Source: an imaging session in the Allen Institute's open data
# A motor cortex neuron stays busy after it stops earning water

A mouse can be taught to move a water spout with the activity of one neuron in its motor cortex. In this session, according to the saved settings, the spout was handed from one neuron to another about half a minute before the main task began, and both cells stayed in view. For the next fifteen minutes the disconnected cell stayed intensely active, and its replacement never took over.

The disconnected neuron, called here the former driver, was the busiest of the 22 cells recorded. Its activity was enough to have won about 64 of the 69 trials. The neuron that now controlled the spout, the new driver, won 33. It was scarcely more active than it had been at rest, and it faded toward the end. The best stretch of performance, twelve wins in a row, came after the experimenter had made the task easier.

The session thus shows a circuit that has not yet relearned. It also shows what interrupts the former driver: failure left it running, while the arrival of the spout and its water shut it down within about two seconds.

## The circuit and the task

The cells were excitatory neurons 125 micrometres deep in primary motor cortex, in the upper part of layer 2/3, of a female mouse nearly seven months old. Neurons in this layer combine input from sensory cortex and thalamus, excite one another, and drive the deeper cells that send commands out of the cortex. They carried the slow calcium indicator GCaMP6s and were imaged about 19 times a second. The mouse sat head-fixed in a tube, so running played no part.

Each trial began with a tone and the spout out of reach. Whenever the driver's fluorescence exceeded a threshold the spout stepped closer, faster for a brighter signal. After nine steps, about 6 millimetres, within ten seconds, the next lick released a drop of water. A new trial waited until the driver had stayed below threshold for half a second. Unusually, the protocol also scheduled a pulse of blue light after every trial, typically 2.4 seconds long, during which the cells could not be seen.

The mouse first rested for three minutes. Two further minutes had regular gaps in the imaging, presumably light pulses without the task. It then won eight of nine warm-up trials, with a median time of 2.0 seconds. The last settings stored before the warm-up name the former driver, which is the basis for that label. The warm-up has no saved traces, so this cell's activity before and after the handover cannot be compared directly. How long it had been trained on earlier days is not recorded.

Activity is given in noise units, multiples of a cell's frame-to-frame noise at rest. A cell counts as active above three units, and a burst is a distinct peak above five. Applying the spout's rule to the new driver's recorded signal reproduces 67 of the 69 outcomes, with a typical timing error of 0.06 seconds. The same kind of replay can therefore estimate what another cell, or another threshold, would have earned, though not how the mouse would have reacted.

What is known from other work sets the expectation. In a study of this task by Daie and colleagues (2026, bioRxiv preprint), mice improved within tens of trials. The controlling neuron's response roughly doubled by trial 40, while most of its neighbours changed little.

## The former driver stays active through failure

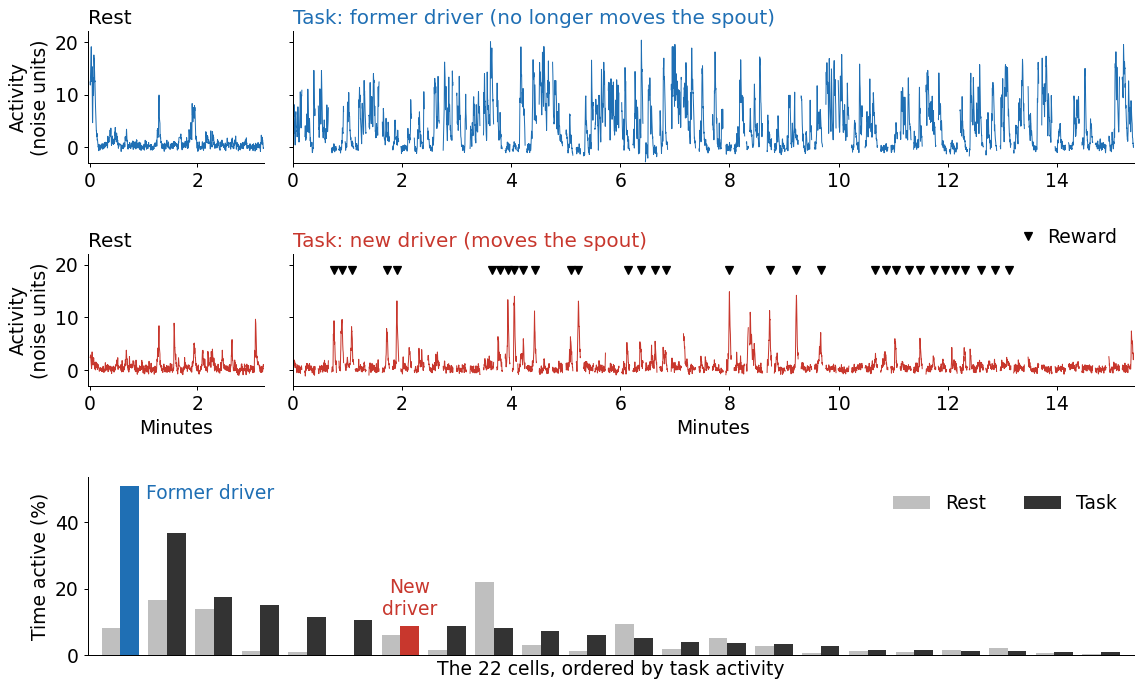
The former driver was active 8% of the time at rest and 1% of the time in the period with light pulses alone. During the task it was active 51% of the time and produced 161 bursts, against 26 from the new driver. Its bursts came irregularly, a median of 2.7 seconds apart within a trial.

It did not weaken on either timescale that could be measured. On missed trials it averaged 5.3 units in the first two seconds and 5.7 in the last two. Across the three thirds of the session it was active 53%, 52% and 49% of the time.

Replayed under its old settings, it would have won 35 of the 36 trials that the mouse missed, and its median winning time across the session would have been 1.4 seconds. That pace flatters it, because it was often already firing at the tone, a head start that the task largely denies a connected cell. Of the 31 trials that began with it nearly silent it would still have won 26, in a median of about 3 seconds. The same replay on its resting activity wins only about a third of the time.

This is the cell's own signal. Measured brain motion accounted for about 2% of its variance, and the background glow shared with the quiet cells for about 5%.

The likeliest mechanism is that the mouse kept repeating whatever had worked before, perhaps a movement or a posture, and that this cell is part of that action. Two observations warn against calling it a private, learned command. The task raised activity in seven other cells too, one of them to 37% of the time, and lowered it in only one. The former driver also fired hard in the first seconds of the rest recording, along with many neighbours, as if the start of scanning had roused the mouse. Training may have built its task activity, or may simply have exploited a cell that fires whenever this mouse exerts itself.

## The new driver is not recruited

The new driver was active 6% of the time at rest, 3% with light pulses alone and 9% during the task. The rise from rest lies within its ordinary fluctuations. It burst 2.2 times a minute in the task and about 1.7 times a minute at rest. Its resting activity, adjusted to the same baseline brightness, would have won 37% of trials under the thresholds in force for the first 48. The mouse actually won 44% of those. Most of that success therefore needs no explanation beyond the cell's spontaneous habits.

It was not wholly indifferent to the task. The start of a trial, marked by both the tone and the spout's withdrawal, lifted 14 of the 22 signals. Most of those rises resembled a small glow shared across the field, but the new driver was among the few that reliably exceeded it. On seven trials the cell burst around the time of the tone and won in under two seconds, where its resting activity predicts about two such wins.

That response did not grow with practice. It averaged 1.9 units in the first third of the session, 1.0 in the second and 0.4 in the last. The fall rests mostly on the seven fast wins, which came between trials 4 and 41. Without them the averages are 0.6, 0.4 and 0.4. The cell's time active went from 12% to 12% to 3%.

The new driver probably received an input at trial onset that was occasionally strong enough to win, and there is no sign that reward strengthened it. The late decline need not be specific to this cell, because some neighbours also quietened and the whole field dimmed slightly. The focal plane is an unlikely cause, since late in the session it lay within about a micrometre of its resting position.

## A winning streak with almost no bursts

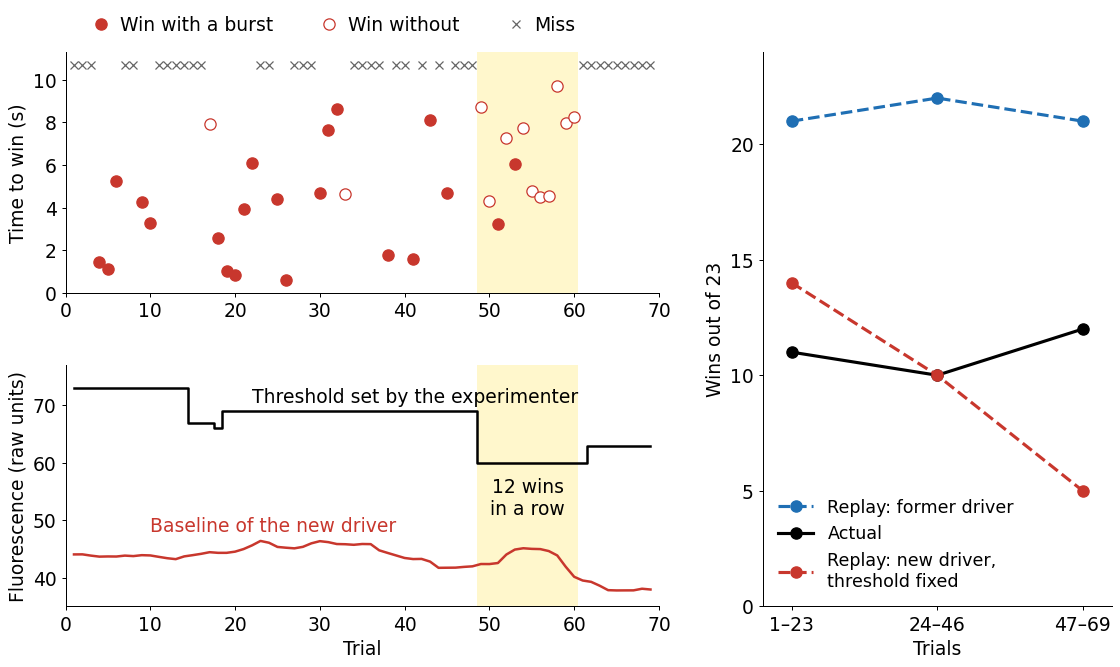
Trials 49 to 60 were all wins, and a plot of success alone would suggest that the mouse had finally understood. The streak began just as the experimenter lowered the threshold, from about 1.7 noise units above the cell's typical brightness to 0.9. At that setting small flickers, including measurement noise and background glow, were enough to nudge the spout forward.

The character of the wins changed accordingly. Before the streak, 19 of 21 wins came with a burst in the new driver. During it, only 2 of 12 did, and the median time to win lengthened from 4.3 to 6.7 seconds. Replayed with the threshold held at its mid-session value, the three thirds of the session yield 14, 10 and 5 wins, where the real counts were 11, 10 and 12. At the lowered threshold, even resting activity would have won about 63% of trials, so the easier rule explains much of the streak, though perhaps not all.

The streak ended as the cell's baseline sank, and the threshold was then raised a little. The last nine trials, the final one cut short, brought no water.

This may have mattered for learning. A circuit can discover which neuron counts only if reward follows that neuron's activity more than the activity of others. During the streak, water mostly arrived without a burst from the new driver. The former driver meanwhile carried on at its usual level, 4.5 units between three seconds and one second before the water, against 4.8 on missed trials. The easy wins therefore did little to single out either cell. That they helped to keep the former driver going is a guess, and it was already persistent before the streak.

## The fastest wins start when the former driver is quiet

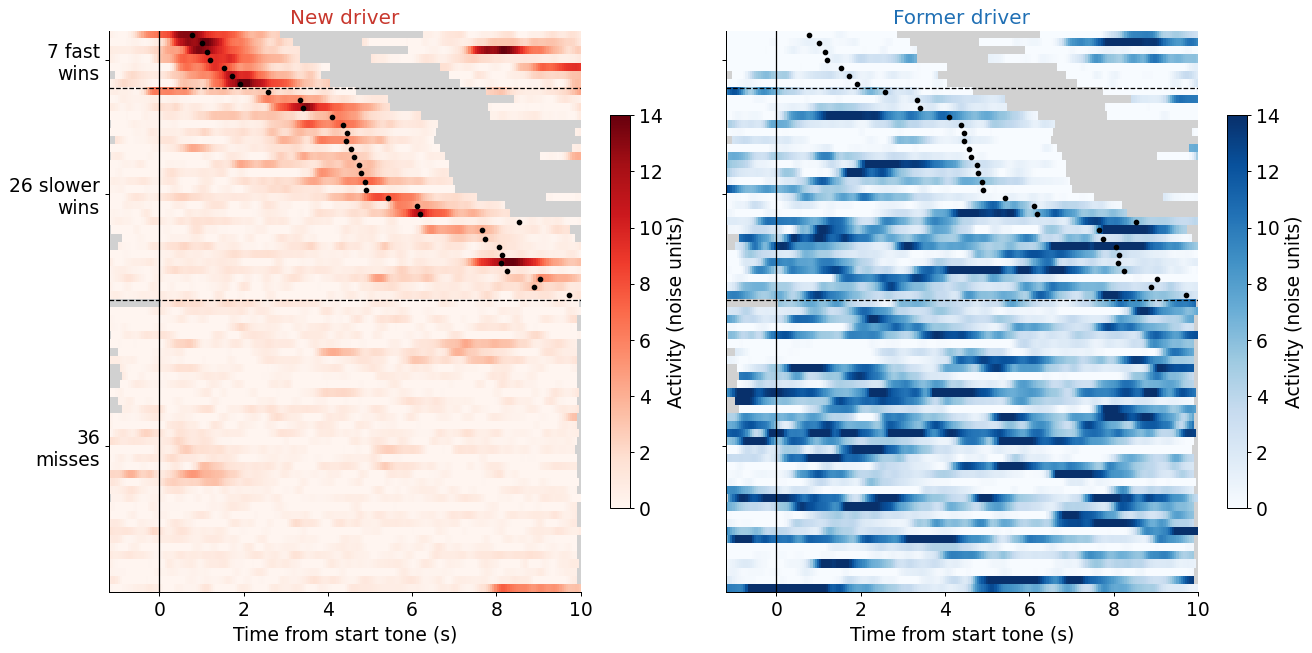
Each row above is one trial, ordered by winning time. Black dots mark the reward, grey marks gaps in imaging, and colour after a gap belongs to the next trial. The new driver wins mostly through single bursts, which rise for about 0.9 seconds, bring the spout in and peak as the water arrives. The former driver fills the misses and is conspicuously absent from the top rows.

In the second before the tone, the former driver averaged 0.1 units on the seven fast wins and 3.7 on the other trials. Fast wins followed on 6 of the 31 trials that began with it nearly silent, and on 1 of the other 37. Because the difference precedes the tone, that trial's reward cannot have caused it. The evidence is only suggestive, however. Seven trials are few and some were consecutive, so the chance probability of 0.002 rises to about 0.05 when their clustering is respected.

The two cells also kept different company. Beyond the shared background, the new driver fluctuated with six neighbours and the former driver with five, and only one cell belonged to both groups. These links were modest, with correlations of 0.12 to 0.30, but kept their sign in both halves of the session.

The drivers do not look like direct antagonists. Their correlation during trials was only −0.04, or −0.12 without the background. At rest it was 0.37, mostly because both joined two brief surges of the whole field, without which it was 0.13. A plausible reading is that they belong to different groups of cells, recruited by different actions. On that guess, a mouse already engaged in its old action as the tone sounds would be less likely to recruit the group containing the new driver.

## Reward quiets the former driver

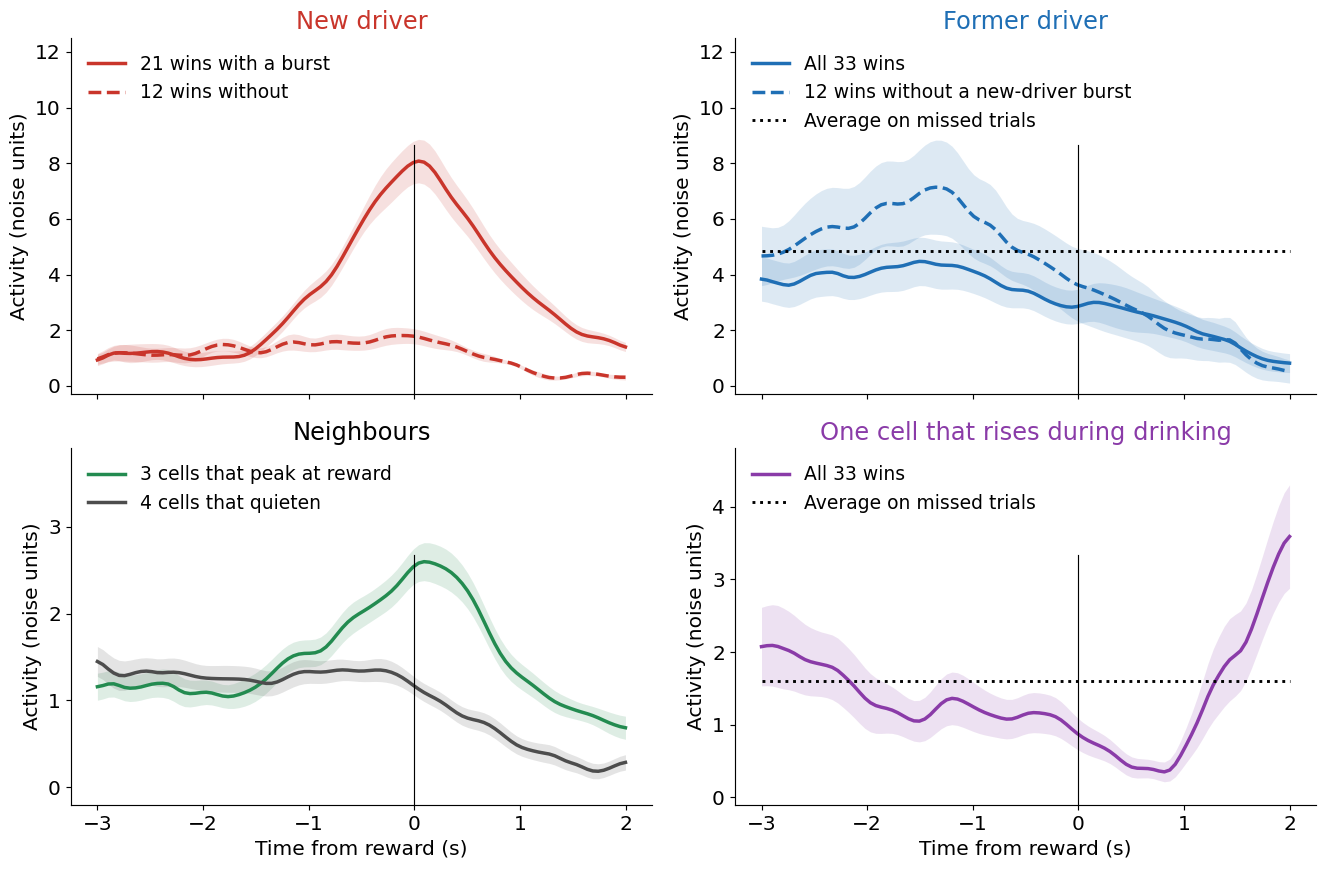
One to two seconds after water arrived, the former driver had fallen to 1.3 units. At the same point in trials that went unrewarded it stood at 4.8. It was already somewhat lower before the water, but from equally low moments in missed trials it went on to average 4.3. Across all 33 rewards, just 3 of its bursts peaked between 0.3 and 2 seconds after the water, where its usual rate during trials predicts about 14.

It was one of nine cells, 41% of those recorded, that were reliably quieter during drinking than at matched moments in missed trials. The drop survived removal of the shared background, and in the former driver and four strongly affected neighbours it also survived allowance for brain motion. The mouse was licking about seven times a second throughout, so these motor cortex cells grew quieter during vigorous movement of the tongue.

The new driver did not have to burst for this to happen. On the 12 wins without a burst, the former driver fell from 6.3 to 1.2 units. Its decline began about a second before the water, as the spout approached, but on nine of those wins licking also began before the water, so either could be the trigger. The simplest mechanism is that the mouse abandons its effort as it prepares to drink, withdrawing the input that sustains these cells. Local inhibition recruited by licking could produce the same result, and inhibitory neurons were not recorded.

How long the quiet lasts is uncertain, because the light pulse hid what came next. Just before the next tone, about seven seconds after the water, the former driver was nearly silent after 19 of the 33 wins, compared with 12 of 35 misses, a difference that could be chance.

## Other cells mark the start and the middle of drinking

Three neighbours rose as the spout arrived, peaking about 0.1 seconds before the water, 0.15 seconds after it and 0.5 seconds after it. Their order is too uncertain to call a sequence. Their peaks remained after allowing for brain motion and background, and they reached broadly similar levels whether or not the new driver had burst, although on the burstless wins they started from higher up. They probably follow the approaching spout or the onset of licking, which usually began just before the spout reached its goal.

The new driver behaved differently. On 12 wins the mouse licked and drank without any burst from it, so its bursts are not an automatic consequence of licking or water.

One further cell ran against the general quieting. It dipped in the first second of drinking, then climbed from about 0.3 units to 3.7 by two seconds, and was still rising when the light pulse hid it. It made a clear rise after 13 of the 33 rewards, compared with about 10% of equivalent intervals in missed trials. The longer the mouse went on licking, the more active this cell was before the next tone (rank correlation 0.66). It may signal the later phase of a drinking bout, such as finding the drop gone, although it was also active 14% of the time at rest, without any water. Daie and colleagues likewise describe activity tied to the end of reward consumption.

## What the session leaves open

The blue light is the largest unknown. The mouse had received an injection of a virus that the records do not name, and the purpose of the light is not stated. Across the 13 presumed pulses given without the task, no cell was reliably more or less active just afterwards than just before. That argues against a strong lingering excitation, but most cells were then too quiet to reveal suppression. In the task the former driver was about a third lower after the pulses that followed misses, which the end of the trial could equally explain. Events during the pulses and effects on synaptic plasticity are unseen, and there were no task trials without light for comparison. The failure to relearn cannot be attributed to the light, nor assumed to be independent of it.

The sample is also narrow: one mouse, fifteen minutes, and 22 cells chosen by the experimenter, with no record here of limb movements or arousal. The fractions describe these cells and should not be extended to the whole layer.

Within those limits, the session shows that a layer 2/3 neuron can stay intensely active for at least 69 trials in which its activity earns nothing. One possible reason is that the mouse had little cause to change. The new driver's occasional bursts, and later a lenient threshold, delivered water on nearly half of the trials while the former driver went on firing.

